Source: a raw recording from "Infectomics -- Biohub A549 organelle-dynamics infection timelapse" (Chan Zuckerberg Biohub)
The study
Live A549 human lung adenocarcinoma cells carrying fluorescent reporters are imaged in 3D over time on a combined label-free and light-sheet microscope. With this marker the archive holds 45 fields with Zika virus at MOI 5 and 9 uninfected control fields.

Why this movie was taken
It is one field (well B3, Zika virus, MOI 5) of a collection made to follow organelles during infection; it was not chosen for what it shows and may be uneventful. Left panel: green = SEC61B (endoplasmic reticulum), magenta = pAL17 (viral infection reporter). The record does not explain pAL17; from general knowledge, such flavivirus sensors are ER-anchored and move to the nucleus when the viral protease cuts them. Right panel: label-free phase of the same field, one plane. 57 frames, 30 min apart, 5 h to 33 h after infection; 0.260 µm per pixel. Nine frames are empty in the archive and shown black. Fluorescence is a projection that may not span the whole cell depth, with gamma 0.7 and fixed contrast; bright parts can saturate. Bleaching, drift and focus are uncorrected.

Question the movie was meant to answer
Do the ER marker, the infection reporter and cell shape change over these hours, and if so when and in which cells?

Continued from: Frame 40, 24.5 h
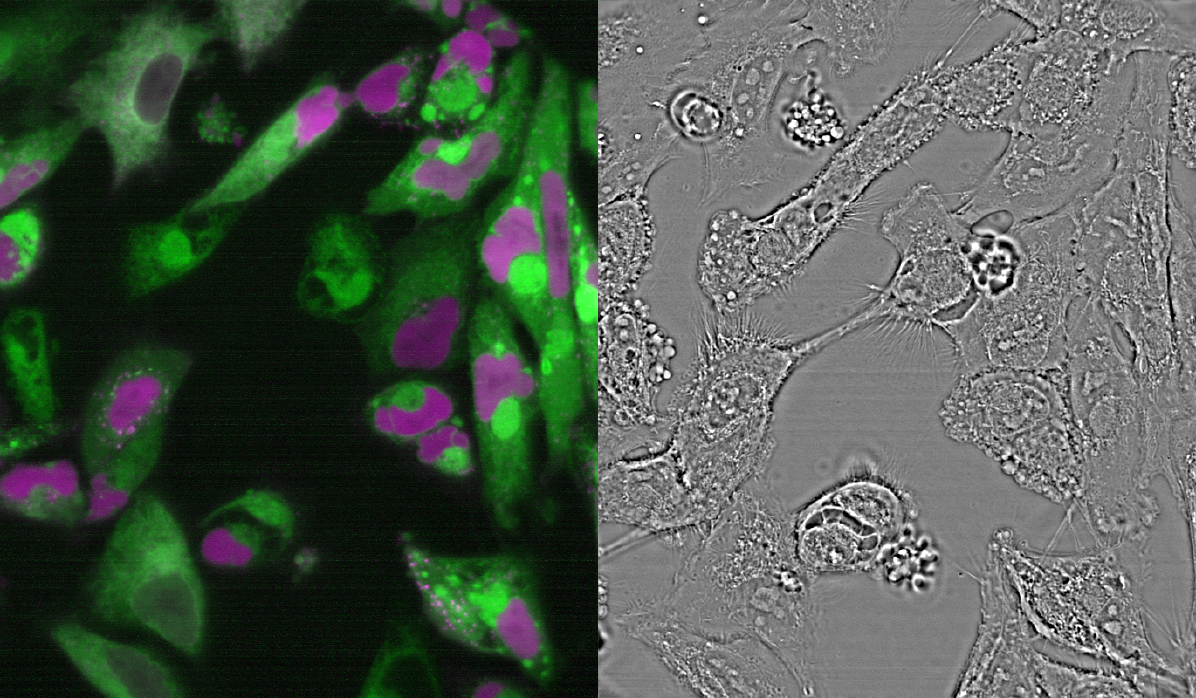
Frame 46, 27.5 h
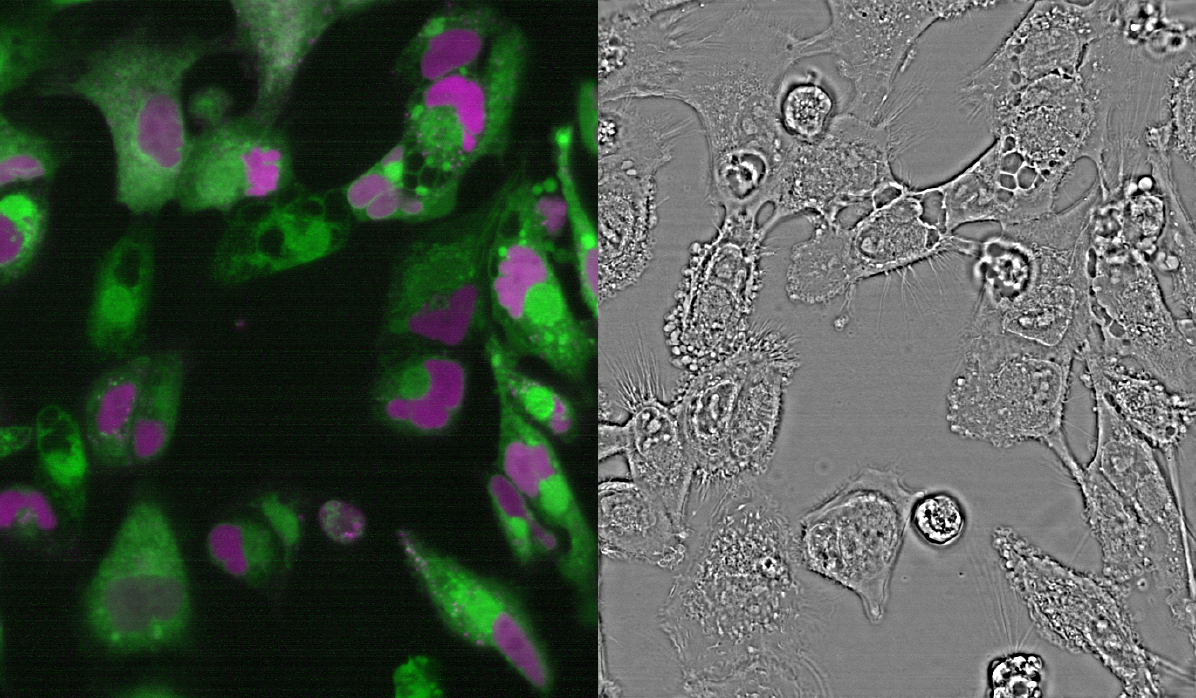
The large cell near the upper edge now gives the cleanest evidence for protease-driven pAL17 entry. Its nucleus held only about 0.6 of the cytoplasmic signal until 25.0 h, passed it by 25.5-26.0 h, and reached about three times it by 27.5 h while the cytoplasm dimmed and the cell stayed spread. Mitotic re-import cannot explain this, nor does a neighbour's nucleus overlap it; a leaky envelope remains possible. The large lower-left cell, a weak expresser, makes a fainter version of the same shift: its nucleus, dimmer than its cytoplasm at 24.5 h, is now about twice as bright as it. Infection may therefore be reporting hours later in some cells than in others. The elongated daughter kept its nuclear signal as it shortened and its nucleus became lobed.

Between 25.5 and 27.5 h, a cell with a large ER mass filled with clear vacuoles bordered by SEC61B, as the left-margin SEC61B-rich cell had from 20-21 h. From other work, Zika can swell the ER into such vacuoles, sometimes before paraptosis-like death (PMC6971992); endosomal vacuoles are an alternative.

Cell loss continues: the right-hand spindle abruptly retracted by 27.5 h, leaving a small, irregular nuclear remnant beside blebs, probably dying. Two earlier apoptotic clusters became smooth spheres, possibly through secondary necrosis. The SEC61B-rich cells remain nearly pAL17-negative.

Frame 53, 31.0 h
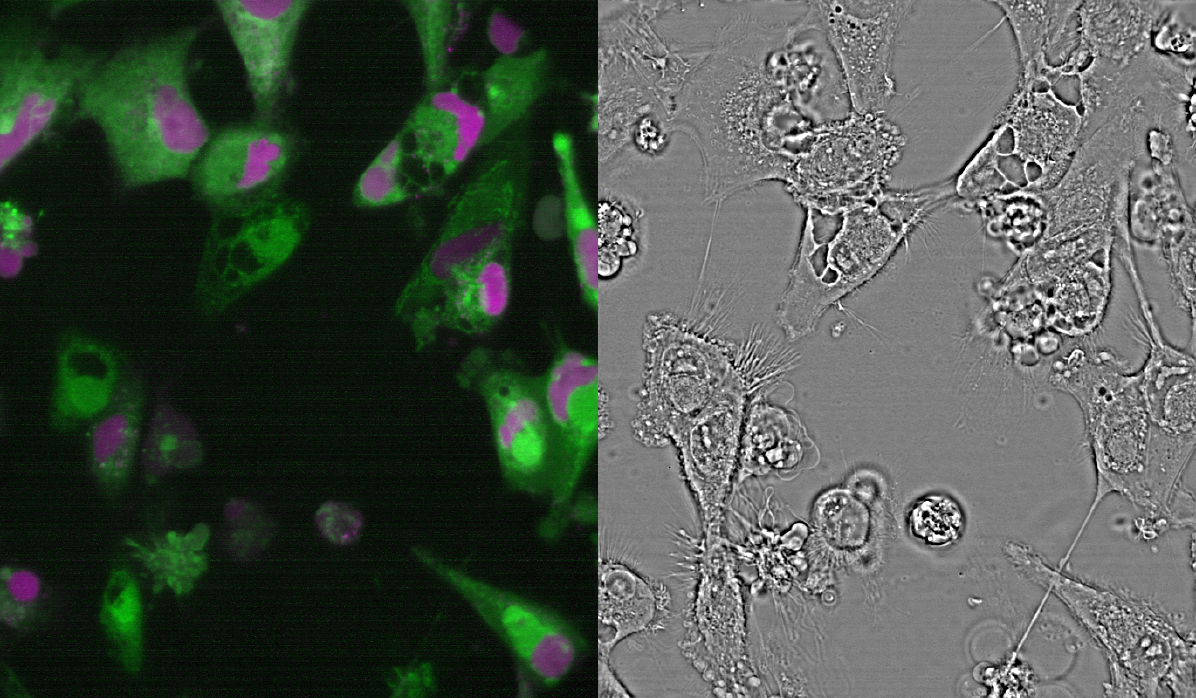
Cell loss has accelerated, and the cells seem to be dying in more than one way. The large lower-left cell was still spread at 29.5 h, but by 30.0 h it had broken into a rosette of SEC61B-positive fragments; its faint pAL17 had already become two to three times stronger in the nucleus than in the cytoplasm, so its death followed a weak reporter shift. The left-margin cell fragmented by 30.5 h into pAL17- and SEC61B-bearing bodies, as in apoptosis. In contrast, the isolated kidney-nucleus cell kept its shape until 29.5 h, rounded by 30.0 h, then lost most of both signals within half an hour as clear blebs swelled beside it. That suggests membrane rupture, or lytic death. Another kidney-nucleus cell, on the right of the gap, was spread at 30.5 h; by 31.0 h its nuclear signal had gone and a blebbing cluster lay close by, so it probably collapsed and began to detach.

The vacuolated cell and a nearly pAL17-negative, SEC61B-rich neighbour carry larger, SEC61B-bordered vacuoles, probably through swelling or fusion, yet stay attached. The large upper cell keeps its nuclear pAL17, supporting sustained entry. Cells now cover about half the view, down from three-quarters at 9.5 h, whereas one uninfected field had filled to about 85% by this time. Late cytopathic infection is therefore the likeliest cause.

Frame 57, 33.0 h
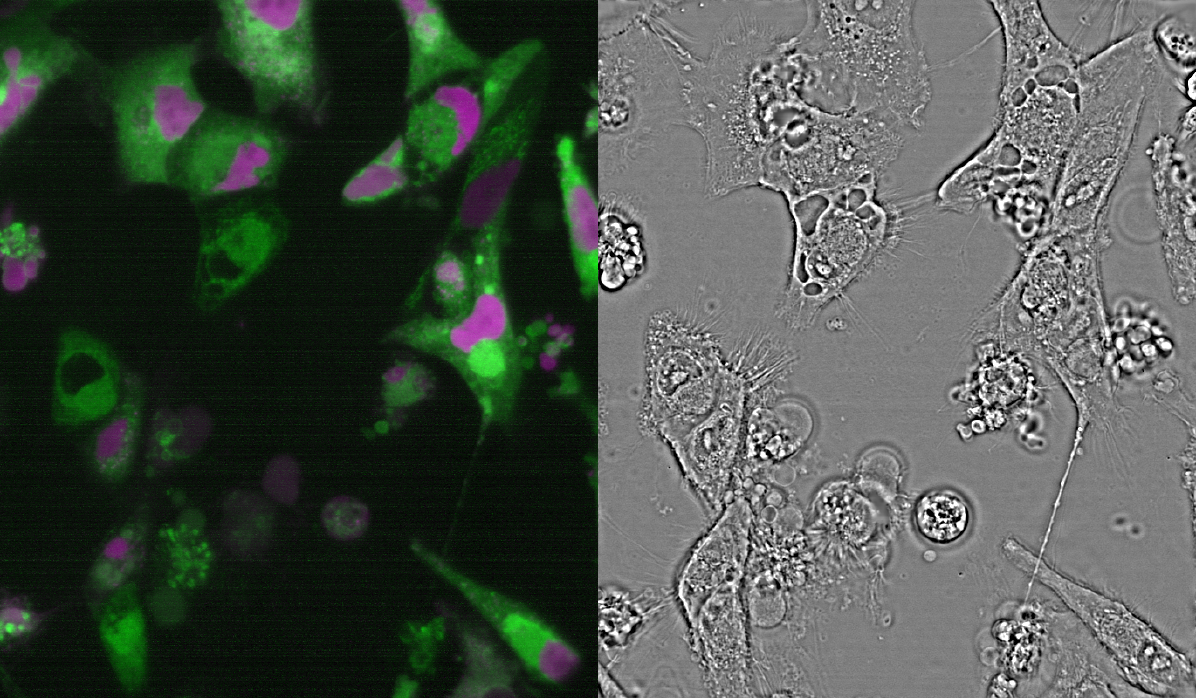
Compact perinuclear ER and strong nuclear pAL17 can precede abrupt death, but do not fix its timing. Beside the gap, a cell with a crescent nucleus around a dense SEC61B mass was still spread at 32.5 h; by 33.0 h a cluster of separate pAL17- and SEC61B-bearing bodies lay in its place, probably after apoptosis. Its neighbour, with a similar ER mass, stretched upward and survived. That survivor's nuclear pAL17 strengthened by 32.0 h without rounding; cleavage is possible, but its nucleus also unfolded and moved clear of overlying ER.

Vacuoles in the two vacuolated cells became smaller by 33.0 h, so swelling is at least partly reversible and need not lead straight to paraptosis-like death. A smaller cell above the survivor shrank around a compact nucleus, possibly beginning to die.

A SEC61B-rich cell at the lower left carries pAL17 barely above background in nucleus and cytoplasm alike, so its dark nucleus says nothing about infection. Overall, ER compaction, reporter entry and death proceed unevenly between cells. Uninfected fields of the same age keep pAL17 in the cytoplasm, at about twice the nuclear level, keep their ER spread, and have grown dense. That makes Zika the likeliest cause of the whole sequence, though it cannot explain which cell dies when.

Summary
SEC61B marks the ER, where Zika translates and replicates its genome. pAL17 behaves like an ER-anchored sensor that enters the nucleus when the viral protease cuts it. From 5 to 12 h the A549 cells mainly spread, migrated and partly bridged a gap. Cells divided around 12-13.5, 16.5, 18, 21.5 and 22.5 h, while pAL17 usually left and quickly re-entered the nuclei.

Nuclear pAL17 was about 0.7 of the cytoplasmic level at 5-7.5 h, 0.9 at 8-8.5 h, 1.2 at 9.5-10 h, 1.8 at 12 h and 2.9 by 16.5 h. In three uninfected fields it stayed at 0.5-0.75 throughout, and a second infected field rose on the same schedule. From about 13.5 h ER gathered into dense patches, which became compact masses or rings by 16.5-21 h. SEC61B-bordered vacuoles appeared from 20-21 h. Deaths began at 18.5 h and became frequent after 23 h; by 33 h the sheet was sparse.

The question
Yes for all three, usually in the order reporter, ER, then death, but unevenly between cells. The reporter shifts in most pAL17-positive cells between 8 and 16.5 h, fitting the roughly 8 h onset of a similar sensor in dengue (PMC9640912). The large upper cell follows late, at 25.5-27.5 h without dividing, and is the cleanest single case. Compact ER is clear at 16.5-21 h, including in SEC61B-rich cells nearly lacking pAL17. Lasting shape collapse runs from 18.5 to 33 h; earlier rounding was often mitosis or reversible contraction. Uninfected fields keep pAL17 cytoplasmic and ER spread, show only isolated dying cells and grow dense, so infection is the likeliest cause. The controls share one well, and no protease-dead sensor was used, so cleavage itself is inferred.

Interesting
1. Compact ER masses and rings sit beside nuclei, even in pAL17-poor cells, and resemble the ring-shaped Zika compartment and bean-shaped nucleus seen in other cells (PMC8699624). Lobed nuclei are not the sign, because uninfected cells have them; the ER compaction is. I am fairly confident of a viral cause. Staining for double-stranded RNA, NS3 and centrosomes would test it.

2. Mitosis moves pAL17 without requiring new cleavage: nuclear signal disperses, then usually returns within about half an hour. One pair near the upper edge kept weak nuclei, and measured nuclei in uninfected fields, where cells also divide, stayed dim, so division re-imports reporter that is already free. I am fairly confident; a chromatin marker and a protease-resistant sensor would check it.

3. Cells seem to die differently: several fragment like apoptotic cells, one lost both signals as clear blebs swelled, and vacuolated cells partly recovered. Neither strong nuclear pAL17 nor a compact ER mass predicted when a cell died. Distinct death pathways are possible, but I am only moderately sure. Caspase and membrane-integrity dyes, with caspase inhibition, would separate them.

